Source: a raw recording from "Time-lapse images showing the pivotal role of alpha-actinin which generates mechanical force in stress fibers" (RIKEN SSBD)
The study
The authors use mouse C2C12 myoblasts expressing either an shRNA against all four isoforms of the actin crosslinker alpha-actinin or a non-targeting shRNA. The collection has confocal time-lapse of stress fibers, FRAP of GFP-actin on a stress fiber, and phase-contrast migration movies on fibronectin-coated glass or 2.3 kPa polyacrylamide gel.

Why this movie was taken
It is one of several control recordings in a single-cell migration assay that compares control and knockdown cells on stiff and soft substrates. Live cells with the non-targeting shRNA were seeded sparsely on soft (2.3 kPa) fibronectin-coated gel and grown overnight. Grey is phase contrast (37 C, 5% CO2), with no fluorescence. Single panel, 353 x 265 µm, 0.441 µm per pixel; 25 frames, 10 min apart, 0 to 240 min. No stimulus or drug is recorded. One of 7 focal planes (2 µm apart), the sharpest overall, is shown throughout, so parts of cells may be out of focus. Contrast is fixed and bright halos can clip; drift and background are uncorrected. Stationary blurred rings or shading are probably optical or out-of-focus material, and whole-field brightness changes probably instrumental (both inferred).

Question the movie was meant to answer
How do individual control myoblasts move and change shape on a soft substrate over 4 hours?

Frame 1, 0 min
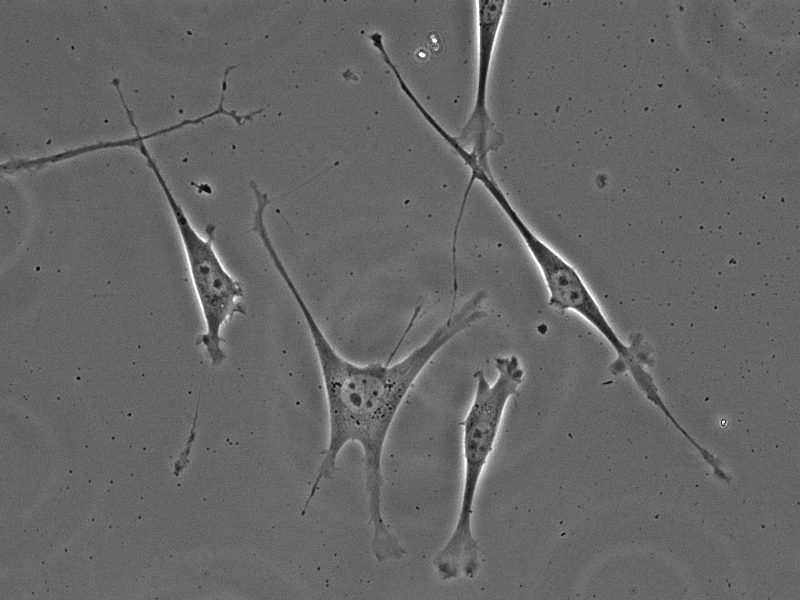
These are control C2C12 myoblasts, muscle precursors crawling singly on soft fibronectin gel with alpha-actinin intact. In such cells, actin polymerization pushes out protrusions, integrins grip fibronectin, and myosin II pulls on actin bundles crosslinked by alpha-actinin, drawing the body forward and freeing the rear. A 2.3 kPa gel yields under that pull, which in many adherent cells limits adhesion growth and stress fibers. The movie asks how normal myoblasts move and reshape under these conditions; actin, adhesions and force are not visible in phase contrast.

After a night on the gel, the cells are attached and polarized, but few have one clear front. Most are narrow spindles, the longest spanning roughly 250 µm, with bright halos suggesting thick, weakly spread bodies. A central cell is flatter and pulls out several arms around a nucleus with prominent nucleoli, so it probably has competing protrusions. The short cell beside it carries small fans at both ends, and the longest spindle has ruffle-like lobes partway along one process. Thin strands may be retraction fibers or slender tails left by earlier movement. The cell entering from above spreads a thin lamella against the longest cell's process, so contact may influence some paths. Direction cannot be judged from one frame.

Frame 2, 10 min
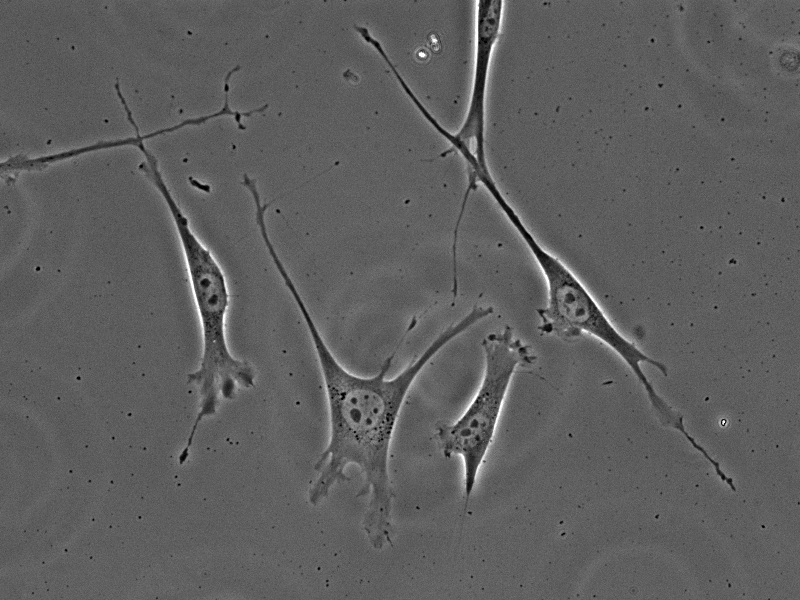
The short cell resolves its two-ended competition. Its lower fan lets go and snaps back roughly 35 µm to a pointed tail trailing a thin strand, while the opposite end widens and advances about 10-15 µm with ruffles. The nucleus barely moves, so this is mostly rear release and shortening rather than whole-cell travel. Myosin II tension probably overcame the lower adhesions. A new ruffling protrusion beside the nucleus shows that polarity is still unsettled, perhaps because freed membrane and actin supply a second front.

The leftmost cell gathers its activity at one end: its flank ruffles disappear, a broad fan opens at the lower end, and the nucleus shifts about 6 µm that way. That end also rejoins a thin remnant whose tip lay about 50 µm beyond it at 0 min, connected toward the cell only by a faint thread, so it is probably re-using its own old tail. The central cell similarly fills in between its lower arms as its upper arm narrows, its nucleus following. The longest cell builds ruffles beside its nucleus, while the cell entering from above loses its contact lamella, possibly a contact response or ordinary protrusion turnover.

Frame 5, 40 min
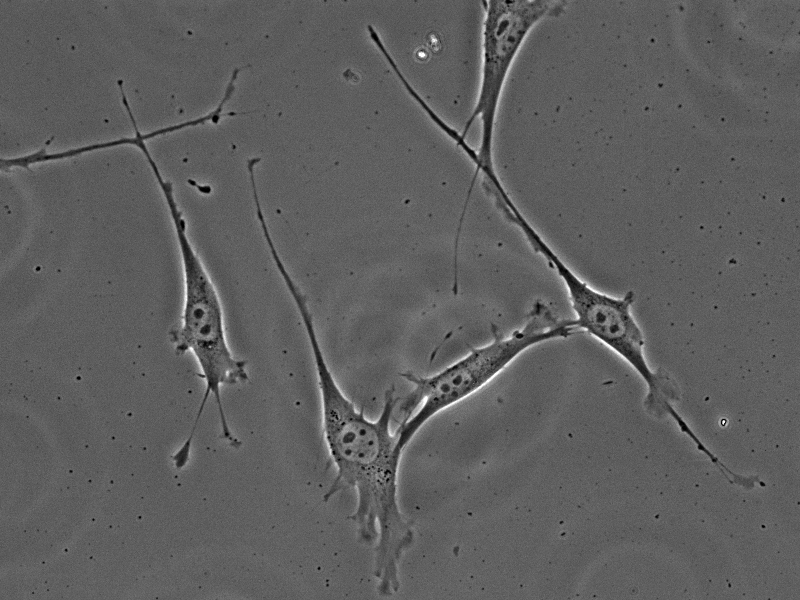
The short cell turns and stretches between two neighbours, showing that its earlier front had not settled. Its pointed tail pulls in first, ruffles then spread on both sides of the nucleus, and by 40 min it is a narrow, roughly 100 µm spindle touching the central cell at one end and the longest cell's body at the other. Its nucleus moves about 20 µm. Tension between the two ends probably narrows it, though phase contrast cannot show whether junctions have formed.

The central cell commits to its lower front: its arm toward the short cell thins and withdraws, beginning before clear contact, while the opposite end advances and the nucleus follows about 13 µm. Its long upper process stays attached, now as a trailing tail. The longest cell's nucleus also moves about 15 µm toward its lower end, almost stopping as the short cell arrives. The leftmost cell's fan collapses into two thin branches as flank ruffles return, so its front was only provisional, although its nucleus still advances about 14 µm.

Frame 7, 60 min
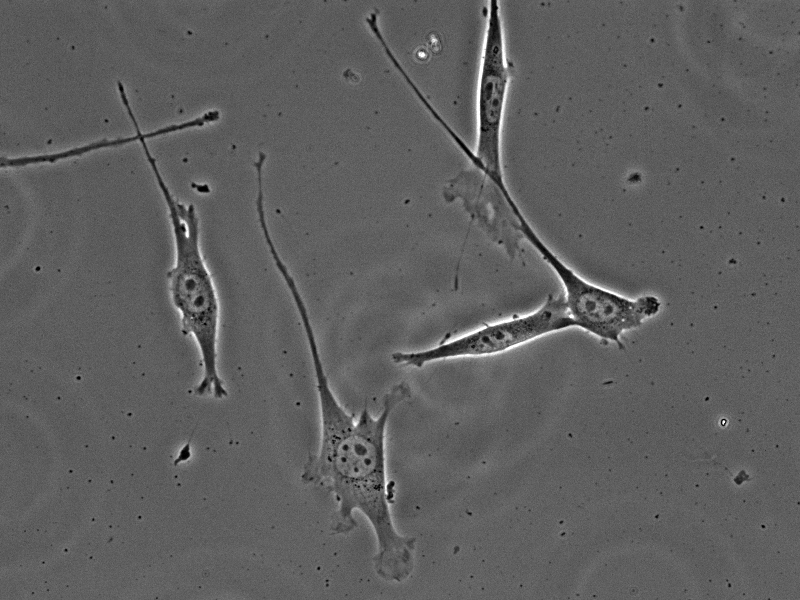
The myoblasts now show that stretched processes can end in abrupt failure. By 50 min the longest cell loses roughly 65 µm of its lower process and the leftmost cell loses both lower branches; each cell leaves a dark scrap on the gel trailing a faint thread. Contraction probably tore the thin processes before their tip adhesions let go. The leftmost cell's nucleus recoils about 13 µm in that step, whereas the longest cell's barely shifts until 60 min and then only about 6 µm, so its body was probably held by other anchors. New protrusions follow: a ruffling lobe beside the longest cell's nucleus, and a regrowing, splayed lower end on the leftmost cell.

The short cell leaves the central cell but stays pressed to the longest cell, its nucleus moving nearly 30 µm that way, so the first contact was weak. The central cell's freed arm ruffles again while its lower front narrows to one lobe, so "commits" was too strong.

The entering cell's nucleus also advances about 26 µm as a broad lamella, probably its own, spreads beyond the longest cell's process. That weakens the idea that contact turns it back.

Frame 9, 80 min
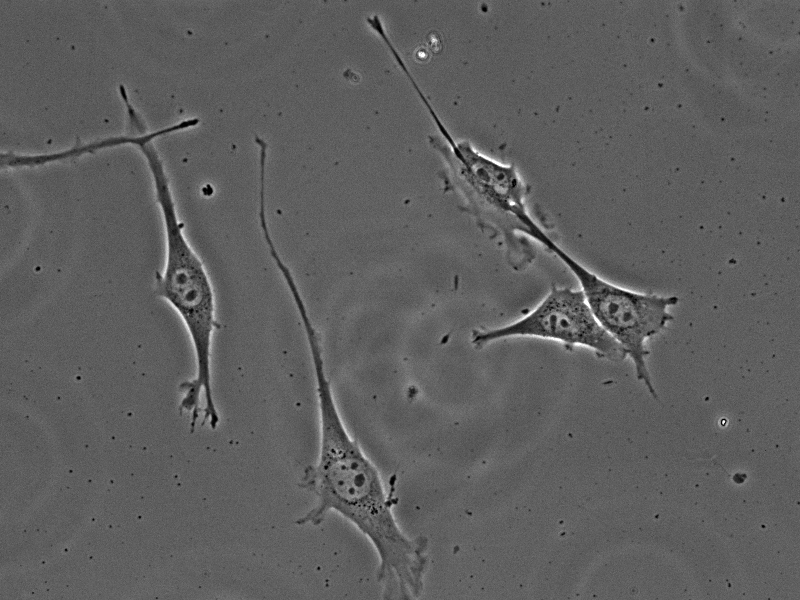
Rear release now turns stored tension into real travel. By 70 min the entering cell pulls its tail in from beyond the field, and the short cell's free end snaps forward about 37 µm, then holds. The entering nucleus advances steadily, about 35 µm over the interval; the short cell's jumps about 19 µm in the release step and 10 µm afterwards. Both cells then spread along the longest cell, the entering cell turning to lie along its process and the short cell flattening against its body. That favours contact as a guide rather than a repellent, though a bright line still separates the two bodies and fusion is not evident.

The central cell loses its contested upper arm and advances its lower lamella past the field edge, its nucleus following about 9 µm, so that front now dominates. The longest cell's fan shrinks as a spike grows nearby.

The leftmost cell's upper process thickens toward its neighbour. By 70 min a thin branch regains its dark scrap, on the very spot its lower tip held before, and by 80 min the scrap is gone from there. The faint thread seen earlier was probably still a tether, so "tore" may overstate that break.

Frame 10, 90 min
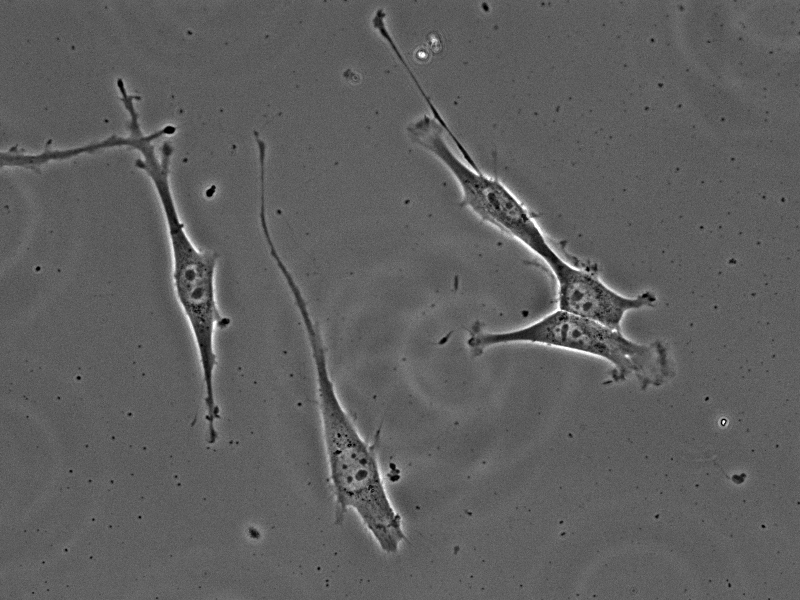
Front loss dominates this interval: protrusions collapse in several cells, and the bodies are drawn toward whatever anchors remain. The longest cell loses its lower spike and its side lobe narrows, and its nucleus moves about 17 µm back toward its still-attached upper process. Tension in that process probably pulls it once opposing adhesions weaken. The short cell instead sends a ruffled fan about 20 µm along and past its neighbour into the vacated space, its nucleus following only about 7 µm. The contact turns and stays narrow and bright, consistent with gliding rather than fusion.

The entering cell swaps its broad lamella for a spindle with a small ruffled fan at its upper end, opposite to its continued nuclear advance of about 13 µm, so its polarity is contested.

The central cell's lower front retracts at least 20 µm, with its flank ruffles, while its nucleus barely shifts; "dominates" was premature. The leftmost cell's lower branches merge into one tip, and the process crossing its upper end shortens about 12 µm.

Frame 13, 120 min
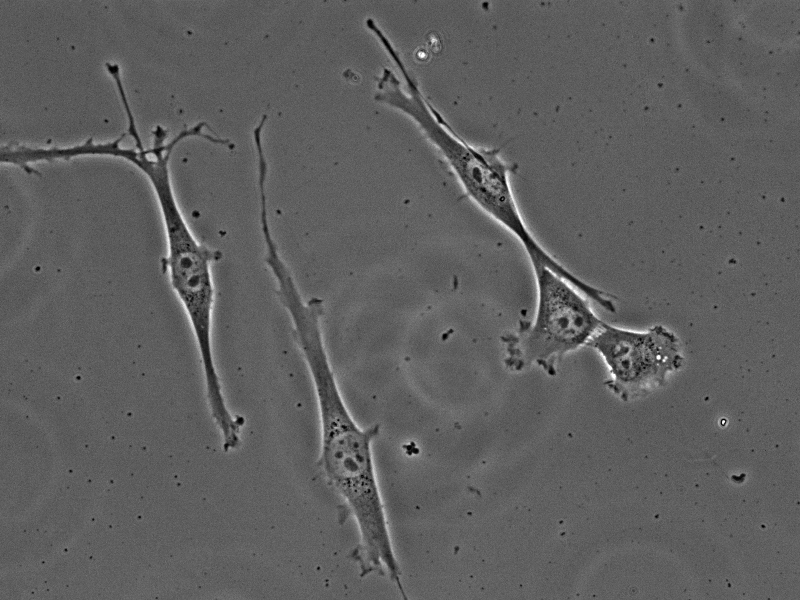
The crowded trio comes apart as its cells polarize in different directions. The short cell releases its long rear process by 100 min, its nucleus jumping about 14 µm, and then opens a broad ruffled lamella away from the longest cell. The longest cell switches sides: its outer process lengthens to 100 min, snaps back about 30 µm by 110 min, and in that same step a thin lamella opens into the space the short cell's rear vacated. It breaks into ruffled lobes by 120 min as the nucleus moves about 7 µm that way. Losing one anchor may free the opposite edge to protrude. By 120 min only bright strands, possibly retraction fibers, bridge the former contact.

The entering cell resolves its contest by reversing: its upper fan advances about 25 µm and its nucleus follows about 12 µm, leaving what is probably its own lower tail beside the longest cell. Contact guidance was therefore temporary; separation could reflect contact repulsion or simply independent traction.

The central cell's nucleus slides about 9 µm back toward its thickening upper process by 100 min, probably drawn there after the front loss, even as its lower front regrows past the field edge by 110 min and then thins to a strand. The leftmost nucleus drifts only about 6 µm.

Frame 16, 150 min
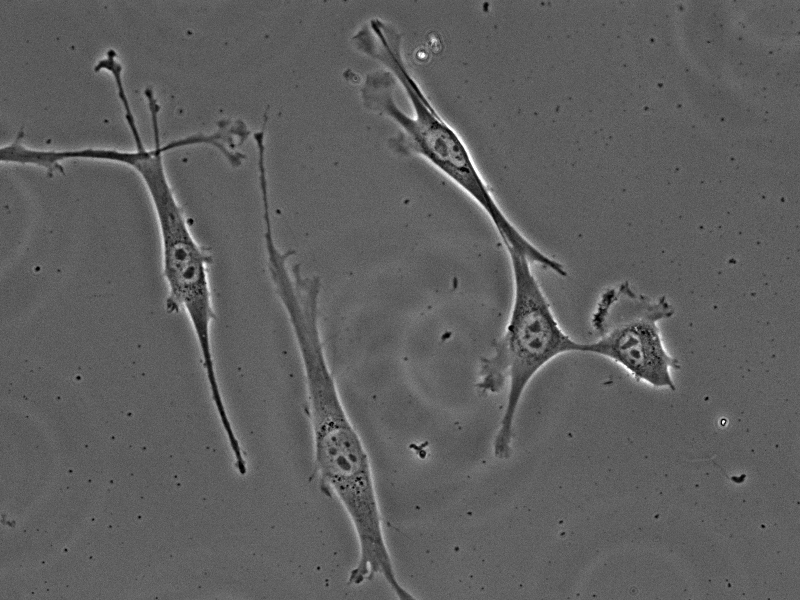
The trio is still pulling apart, but not cleanly: what I called strands across their former contact becomes a continuous process joining the longest and short cells by 130 min, so "comes apart" was premature. It narrows as their nuclei separate from about 28 to 45 µm, so adhesion, or at least unreleased overlap, probably holds; fusion is not shown. The longest cell's ruffled lobes merge into a lower arm that lengthens about 24 µm by 150 min, its nucleus following about 17 µm.

The entering cell confirms its reversal. Its nucleus advances about 21 µm, fastest before 130 min, while its tail thins, reaches the short cell's lamella, then springs back roughly 35 µm by 150 min. The short cell loses its outer lamella and ruffles on the side the tail touched; contact or released tension could explain this switch.

The central and leftmost cells mainly remodel processes, with little nuclear travel, so protrusion alone still does not move them.

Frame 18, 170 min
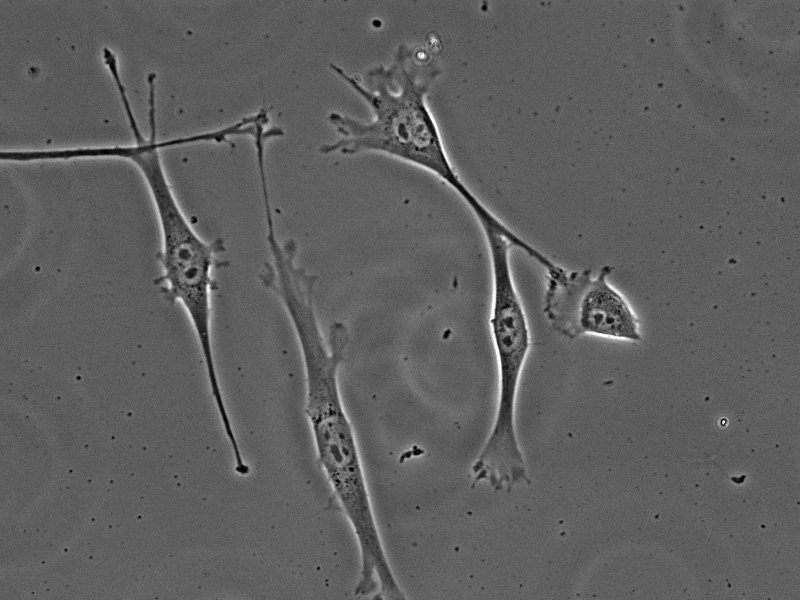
The longest cell now loses two attachments. Its bridge to the short cell is gone by 160 min and its nucleus shifts about 12 µm away, mostly in that first step, which fits release of a contact under tension; the adhesion I inferred was temporary. Its upper process, whose tip had held almost the same place since 0 min, is a mere thread at 160 min and gone by 170 min. A small round dark body remains at the tip's site, probably its pinched-off end. The cell meanwhile loses its flank ruffles, narrows into a spindle and opens a fan at its lower arm, which advances about 14 µm, so losing the old anchor may favour that end.

The short cell swings its front back toward the vacated gap. Its lamella spreads to meet the entering cell's tail by 160 min, its opposite foot then pulls in about 25 µm, and its nucleus travels about 20 µm. Spreading onto that tail weakens my suggestion that touching it repels this cell.

The entering cell keeps reversing, opening a broad, many-lobed front as its nucleus advances about 15 µm. The process crossing the leftmost cell reaches the central cell's upper tip, with no clear withdrawal yet; both those cells' nuclei barely move.

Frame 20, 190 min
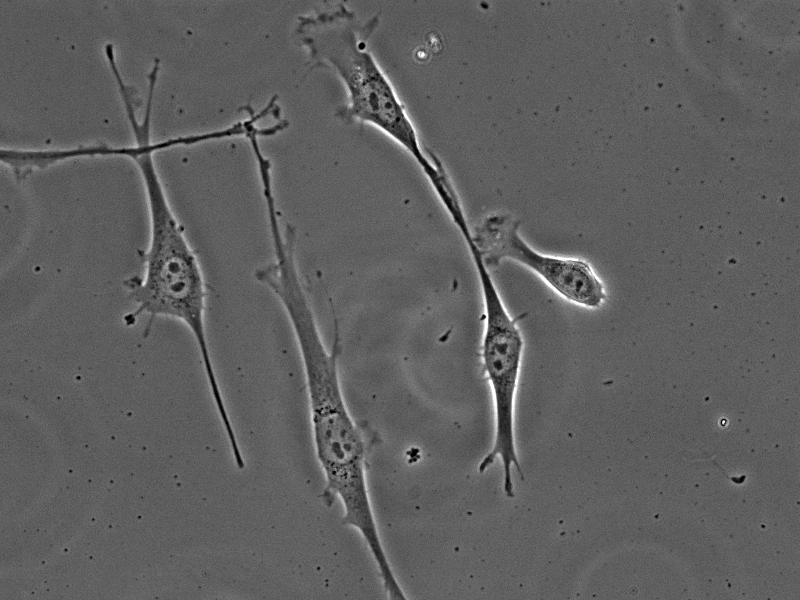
The short cell now completes the front switch begun last interval. By 180 min it extends along the entering cell's tail while a foot reaches about 10 µm the other way. By 190 min that foot has pulled in roughly 35 µm, and its nucleus has jumped about 18 µm toward the neighbours in that step. Its bright, compact body and ruffled fan fit rear release followed by contraction toward the holding front. The fan now meets the longest cell's process, so that contact was only briefly lost.

The entering cell continues away, merging its many lobes into one lamella by 180 min as its nucleus advances about 20 µm. By 190 min its front has taken up the round body left at the longest cell's old tip and moved it about 12 µm toward its own nucleus, against the cell's advance, as rearward actin flow could do. Its tail no longer reaches the short cell by 190 min, consistent with another tail release. The longest cell's nucleus follows its lower front about 11 µm even as that fan splits into prongs.

The leftmost cell swaps ruffles for a one-sided lobe, which partly withdraws after its nucleus shifts about 6 µm. The central cell's nucleus barely moves.

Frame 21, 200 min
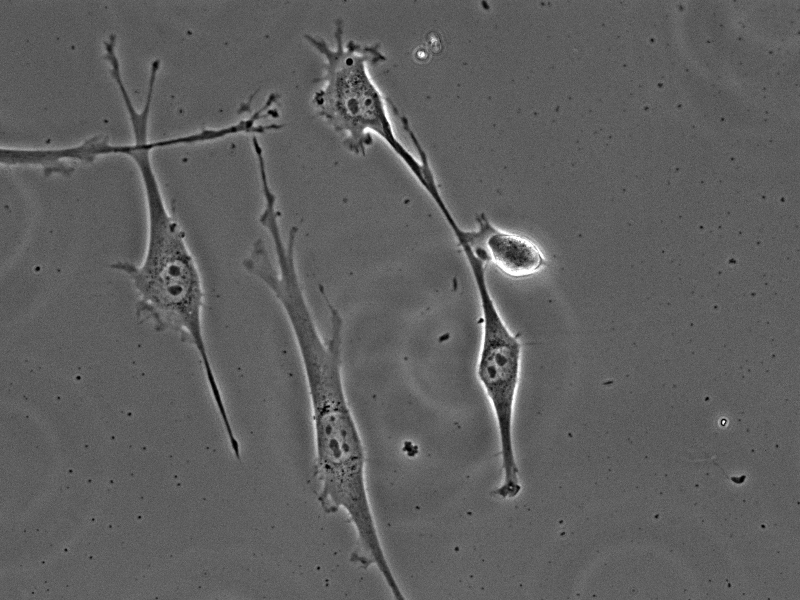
The short cell carries its contraction almost to rounding. It shortens to a compact body about 25-30 µm long with a very bright halo, its centre moving about 30 µm toward the longest cell's process, while the ruffled fan shrinks to a small forked foot there. Rear adhesions have probably let go, so cortical tension pulls the body onto its remaining anchor. Its nucleoli are no longer distinguishable; thickness and focus could hide them, but entry into mitosis or the start of detachment would also fit. The next frames should tell: respreading, division or loss.

The entering cell's smooth lamella breaks into spiky ruffles at its front and flank while its nucleus still moves about 9 µm, mostly sideways. The longest cell gathers its prongs into one tip, its nucleus following about 5 µm. The central cell's upper tip separates slightly from the crossing process, another brief contact, and the leftmost cell regrows flank ruffles; neither nucleus travels far.

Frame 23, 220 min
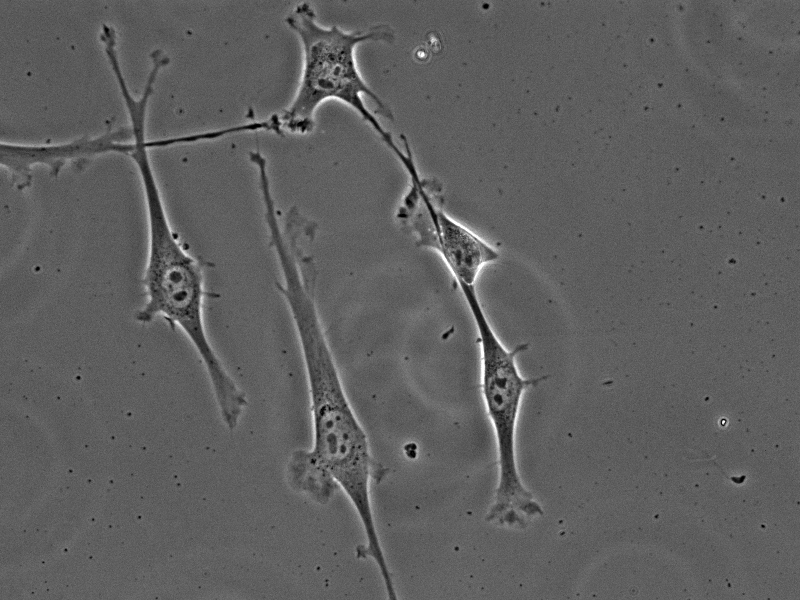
The short cell respreads, so its near-rounding was a temporary contraction rather than division or loss. Its anchored foot becomes a ruffling front: it crosses the longest cell's process by 210 min and opens into a thin lamella on the far side by 220 min. The body follows about 20 µm, mostly in the second step, flattening until nucleoli show again. A small rear foot appears and then shrinks to a point. The process therefore neither stops nor steers this cell, probably because the lamella grips gel beyond it.

The entering cell spreads a broad ruffled lamella by 210 min, then splits it into arms, one meeting the tip of the process that crosses the leftmost cell. Actin-driven spreading probably gives way to contraction between local adhesions; its nucleus advances about 17 µm. The longest cell's lower tip reopens as a fan, advancing about 11 µm with its nucleus.

The leftmost cell's lower tail shortens about 12 µm, then broadens at its tip. The central cell swaps flank ruffles from one side to the other; neither nucleus travels far.

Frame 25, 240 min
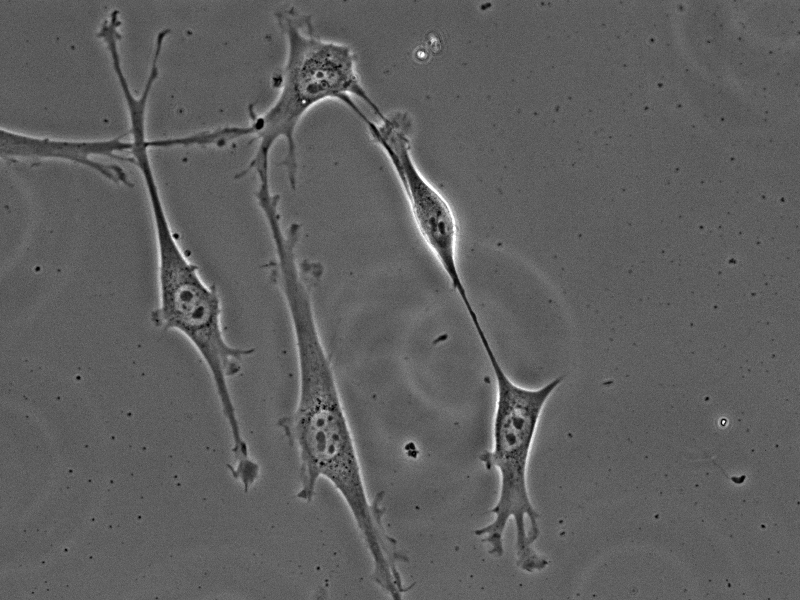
The short cell gives up its crossing lamella and turns along the longest cell's process, which corrects my view that the process does not steer it. That lamella is gone by 230 min. By 240 min the cell is a spindle with a ruffled fan near the entering cell's arms, and its nucleus has moved about 17 µm, mostly in the second step. The longest cell goes the other way, its nucleus advancing about 16 µm as its fan splits into prongs. A thin, straight thread still runs between them while their nuclei separate from about 62 to 94 µm. At 230 min it continues alongside the short cell's body, so it is probably the longest cell's own upper process drawn out under tension, rather than a new link between the two.

The entering cell enlarges one fan, then withdraws it by 240 min as another arm spreads over the central cell's upper tip; its nucleus barely travels. The leftmost cell's tail extends about 28 µm, mostly by 230 min, its nucleus following about 10 µm. The central cell loses its side lobe.

Over four hours, these control myoblasts move mainly in bursts, travelling when one front holds and the opposing anchor yields.

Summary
C2C12 myoblasts move by linking protrusion, adhesion and contraction. Actin probably drives the fans and ruffles, while myosin tension stretches the body until one anchor yields. At 0 min the cells are spindles or multi-armed, mostly without one clear front. By 10 min the short cell's rear snaps in, and by 50 min the longest cell loses about 65 µm of process. From 60 to 80 min rear release carries the short and entering cells along the longest cell. After 90 min the trio separates and rejoins repeatedly: the longest cell swaps sides at 110 min, the entering cell reverses by 120 min, and the longest cell's oldest anchor is lost by 170 min. The short cell nearly rounds at 200 min and respreads by 220 min. At 240 min the short and longest cells are moving apart, a thin process, probably the longest cell's own, still running between them. The central and leftmost cells remodel processes throughout with little travel. No division or clear fusion appears; a dividing cell in a knockdown recording becomes a smooth sphere and splits, unlike the short cell. Actin, adhesions and force were never visible.

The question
Partly answered. The movie clearly shows bursty, weakly persistent movement with repeated switching among spindle, fan and multi-armed shapes. Fibroblasts likewise move discontinuously, by transient protrusion and abrupt tail retraction [PMC10881163]. Estimated net nuclear displacements from 0 to 240 min are about 96 µm (short), 80 µm (entering), 66 µm (longest), 23 µm (central) and 15 µm (leftmost). Paths total roughly 250, 210 and 150 µm for the first three, so turning costs them more than half their travel; single 10 min steps of the short cell range from about 4 to 30 µm. The 10, 50, 70, 110, 120, 170, 190 and 220 min frames show release, reversal and respreading best. Five tracked cells, frequent contacts and cropped processes limit "individual" behaviour. However, an isolated control cell in another recording on this gel goes about 46 µm out by 120 min and about 40 µm back by 240 min, so reversal does not require a neighbour. Without matched measurements of stiff-gel or knockdown cells, neither softness nor alpha-actinin can be credited.

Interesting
1. Protrusion often accompanies or follows release of an anchor: ruffles beside the short cell's nucleus at 10 min, new lobes on the longest and leftmost cells by 60 min, and the longest cell's lamella opening opposite its 30 µm retraction at 110 min. Released membrane tension or freed actin could trigger a new front; in other cells, local Rho-driven contraction activates Rac at the far end through cortical flow [PMC13279283]. Moderate confidence in the sequence, low in the cause. Test: sever tails by laser while imaging a tension probe and Rac activity.

2. Cell processes act as temporary tracks. The short cell lies along the longest cell by 80 min, crosses its process at 210–220 min, then turns along it by 240 min. This could be contact guidance, perhaps relevant to myoblast alignment, or chance. Moderate confidence. Test: compare isolated cells with cells meeting printed lines or cadherin-blocked neighbours.

3. Lost process tips have different fates. The leftmost cell rejoins a remnant by 10 min, leaves a scrap on the same spot by 50 min and regains it by 70 min, with a faint thread visible in between. The longest cell's lower scrap stays on the gel to the end. The round body left at its upper tip by 170 min is taken up by the entering cell's front by 190 min and carried toward its nucleus by 210 min. Threads may let a cell recover its own tips, and neighbours may collect others. Moderate confidence in the positions, low in the body's identity, since drifting debris is not excluded. Test: label cells with different membrane dyes and image faster in several planes.

